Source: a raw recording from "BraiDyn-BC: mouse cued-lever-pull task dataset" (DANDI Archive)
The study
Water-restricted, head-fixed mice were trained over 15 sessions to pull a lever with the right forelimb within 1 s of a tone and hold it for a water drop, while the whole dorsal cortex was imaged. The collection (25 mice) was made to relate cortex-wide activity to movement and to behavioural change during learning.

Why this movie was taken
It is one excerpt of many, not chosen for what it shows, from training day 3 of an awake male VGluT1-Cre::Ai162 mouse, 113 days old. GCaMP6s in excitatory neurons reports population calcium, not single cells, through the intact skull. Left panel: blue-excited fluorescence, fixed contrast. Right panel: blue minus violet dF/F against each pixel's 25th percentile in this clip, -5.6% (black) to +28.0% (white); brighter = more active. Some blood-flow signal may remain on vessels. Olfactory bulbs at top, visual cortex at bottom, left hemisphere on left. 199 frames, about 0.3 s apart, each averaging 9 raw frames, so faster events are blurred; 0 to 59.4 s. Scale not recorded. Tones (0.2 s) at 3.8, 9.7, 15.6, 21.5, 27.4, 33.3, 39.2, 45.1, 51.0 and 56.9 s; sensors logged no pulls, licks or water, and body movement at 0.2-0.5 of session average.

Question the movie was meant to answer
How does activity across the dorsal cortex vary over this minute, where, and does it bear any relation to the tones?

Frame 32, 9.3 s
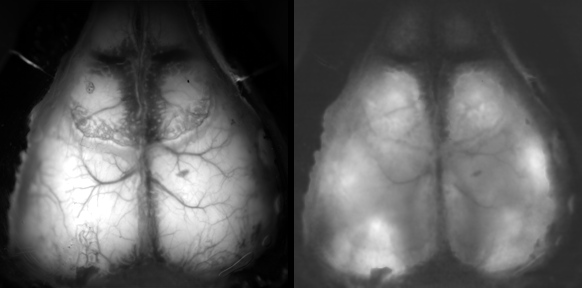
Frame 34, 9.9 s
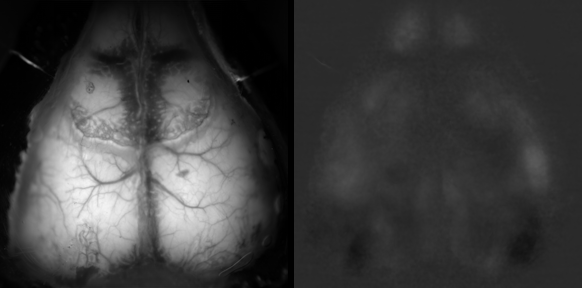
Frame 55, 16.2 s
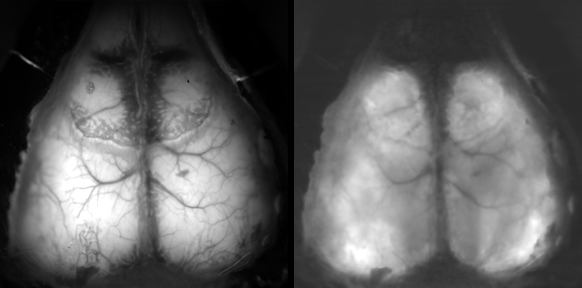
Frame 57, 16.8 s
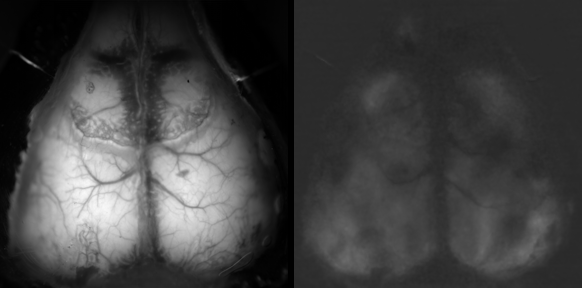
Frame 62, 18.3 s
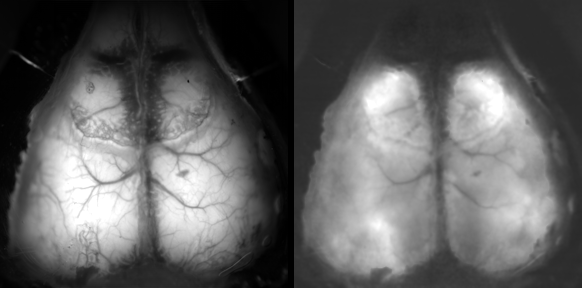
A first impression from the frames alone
Abrupt, self-terminating cortex-wide bursts that recruit even suppressed areas. The frames show excitatory population calcium jumping from near or below reference to high across both hemispheres within one or two 0.3 s steps, then losing most of its signal within about 0.6 s. My notes count about 25 events, mostly 1-2.5 s apart. At 18.3 and 58.8 s lateral somatosensory or anterolateral cortex goes from below reference to active in one step. Low-arousal slow synchrony and GCaMP6-line interictal-like events are both known possibilities. The shifting, often visual, maximum fits the frontal-weighted interictal pattern less well but does not exclude it. Inference: a shared drive, or recurrent excitation near an ignition threshold, ended by recruited inhibition.

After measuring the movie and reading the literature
Brief whole-cortex activity bursts in an idle mouse
While a mouse sat still and ignored every tone, nearly its whole cortical surface brightened and dimmed together about two dozen times in a minute, each time for roughly half a second or less; this could be ordinary drowsy-brain synchrony or abnormal spike-like activity seen in some calcium-sensor mice, and the movie cannot say which.

What decides the cause was not available: pupil, LFP and full-rate frames. Within those limits, the observation stands and its interpretation does not go beyond a guess.

For one minute this mouse missed 10 of 10 tones and hardly moved, while its cortex repeatedly switched on almost everywhere. I measured 27 peaks in mean cortical dF/F, 24 of them narrow and at least 6% tall. In 26 frame steps, over 80% of cortical pixels rose by more than 3%. At 18.3 and 58.8 s, pixels near -3% jumped to +15% and +9% in one frame. But low areas are not specially recruited: prior level and step size are unrelated.

The events come from cortex. They are present in the raw blue panel, and the olfactory bulbs do not follow them; corner and skin pixels carry only a faint copy, consistent with stray light. Tones do not evoke them. Averaging cannot create the synchrony, but the half-second width is near what binning and indicator decay would give an input of 50 to 500 ms, so duration and onset order are unresolved.

Among five other clips, three contain three such events each and two contain none. They therefore occur in two of four mice, and frequently in one clip. Because only that clip lacks task behaviour, state and session cannot be separated.

Low-arousal synchrony is my first choice, at about 50%: the mouse is disengaged, sizes are graded, and maps vary, largest anteriorly in 15 and posteriorly in 10 of 25 events. My own follow-up tests did not help it. Lateral somatosensory and bulb activity do not predict the next interval, movement does not predict burst count, and on day 13 the rate was not higher in quiet seconds.

The main rival, at about 35%, is the epileptiform activity known in some GCaMP6 lines (PMC5604087), whose amplitude, rate, spacing and bilaterality these events match. Frequent posterior maxima and a continuum of sizes argue against it. The source paper states that its animals lacked brief, large aberrant activity, citing Fig. S2, which I could not see. This clip merits a check against that statement; it does not overturn it.

Shared drive, ignition and inhibitory termination, the reader's mechanism, are untested. Both candidate phenomena are in print, so this is a new case of a known kind, in one mouse and mainly one minute.

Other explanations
1) Interictal-like events of tTA/tetO GCaMP6 mice, about 35%. For: >10% dF/F, brief, bilateral, 24/min (0.4 Hz), spacing >=0.9 s, similar events on 3 of 3 days opened for this mouse; Steinmetz gives >10%, 0.1-0.5 Hz, refractory 0.5-1 s and no obvious behavioural sign; Slc17a7-Cre;Camk2a-tTA;Ai93 1 of 5 mice. Duration at the measurement floor allows <200 ms events. Against: published ones are stereotyped, antero-lateral, usually small or absent in visual cortex; here 10 of 25 are largest posteriorly and prominence is a continuum 5.4-20.9%, though 25 events at 0.3 s is a weak cluster test; source authors report none. 
2) Illumination or subtraction artefact, <3%: bulbs do not follow and raw blue agrees. The proposed violet-only test could not be run. 
3) Haemodynamic residue, <3% for the rises, but it could deepen undershoots (inference). 
4) Unlogged twitches, whisking or face movements, about 10%: load sensor known only as 2 s means; 2 of 9 events in other clips coincide with pulls or licks. 
5) Tone responses: not supported. 
6) All-or-none ignition: continuous sizes, no interval-amplitude relation (rho -0.28, p 0.22) give no support; not excluded. 
Averaging and excerpting: 9-frame averaging cannot create the synchrony or the rise, but sets the apparent 0.5-0.6 s width, hides propagation and multiple discharges, and makes onset look one-step. One minute of a 30 min session cannot give a session rate. The 25th-percentile reference of this excerpt sets what counts as below reference.

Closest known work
PMC5604087 (Steinmetz 2017; opened), nearest: same - brief, large, bilateral, widespread GCaMP6 flashes at 0.1-0.5 Hz in awake mice, including one Slc17a7-Cre;Camk2a-tTA;Ai93 mouse; differs - Ai162 is not in its tables, events stereotyped, antero-lateral, rarely visual, tied to LFP. Left as new: such-looking events in one VGluT1-Cre::Ai162 mouse, often largest posteriorly, cause unproven. PMC5401891 (Shimaoka 2017; opened): same - global waves over >50% of dorsal cortex with several motifs; differs - voltage, recovery from pentobarbital, 2.35 Hz. PMC10089924 (opened): bi-hemispheric synchrony rises as arousal falls in awake mice; LFP, no dorsal maps. PMC7758068 (abstract only): head-fixed mice often fall asleep during imaging. Daigle 2018 PMC6086366 and O'Connor 2022 PMC9808917: tried, not in the open collection.

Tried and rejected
Tone-evoked bursts (3 of 10 tones); illumination change (bulb control); saturation and repeated frames; mask choice as cause of the between-movie difference; interval-amplitude and amplitude-trough relations, both null; preferential recruitment of low areas, null across events; lateral somatosensory or bulb level predicting the next interval, null, and movement predicting burst count, null; a separate prominence cluster, not seen. The peak finder also detects slow 2-3 s rises in GC60, so its count of no narrow events there is meaningful for that clip.

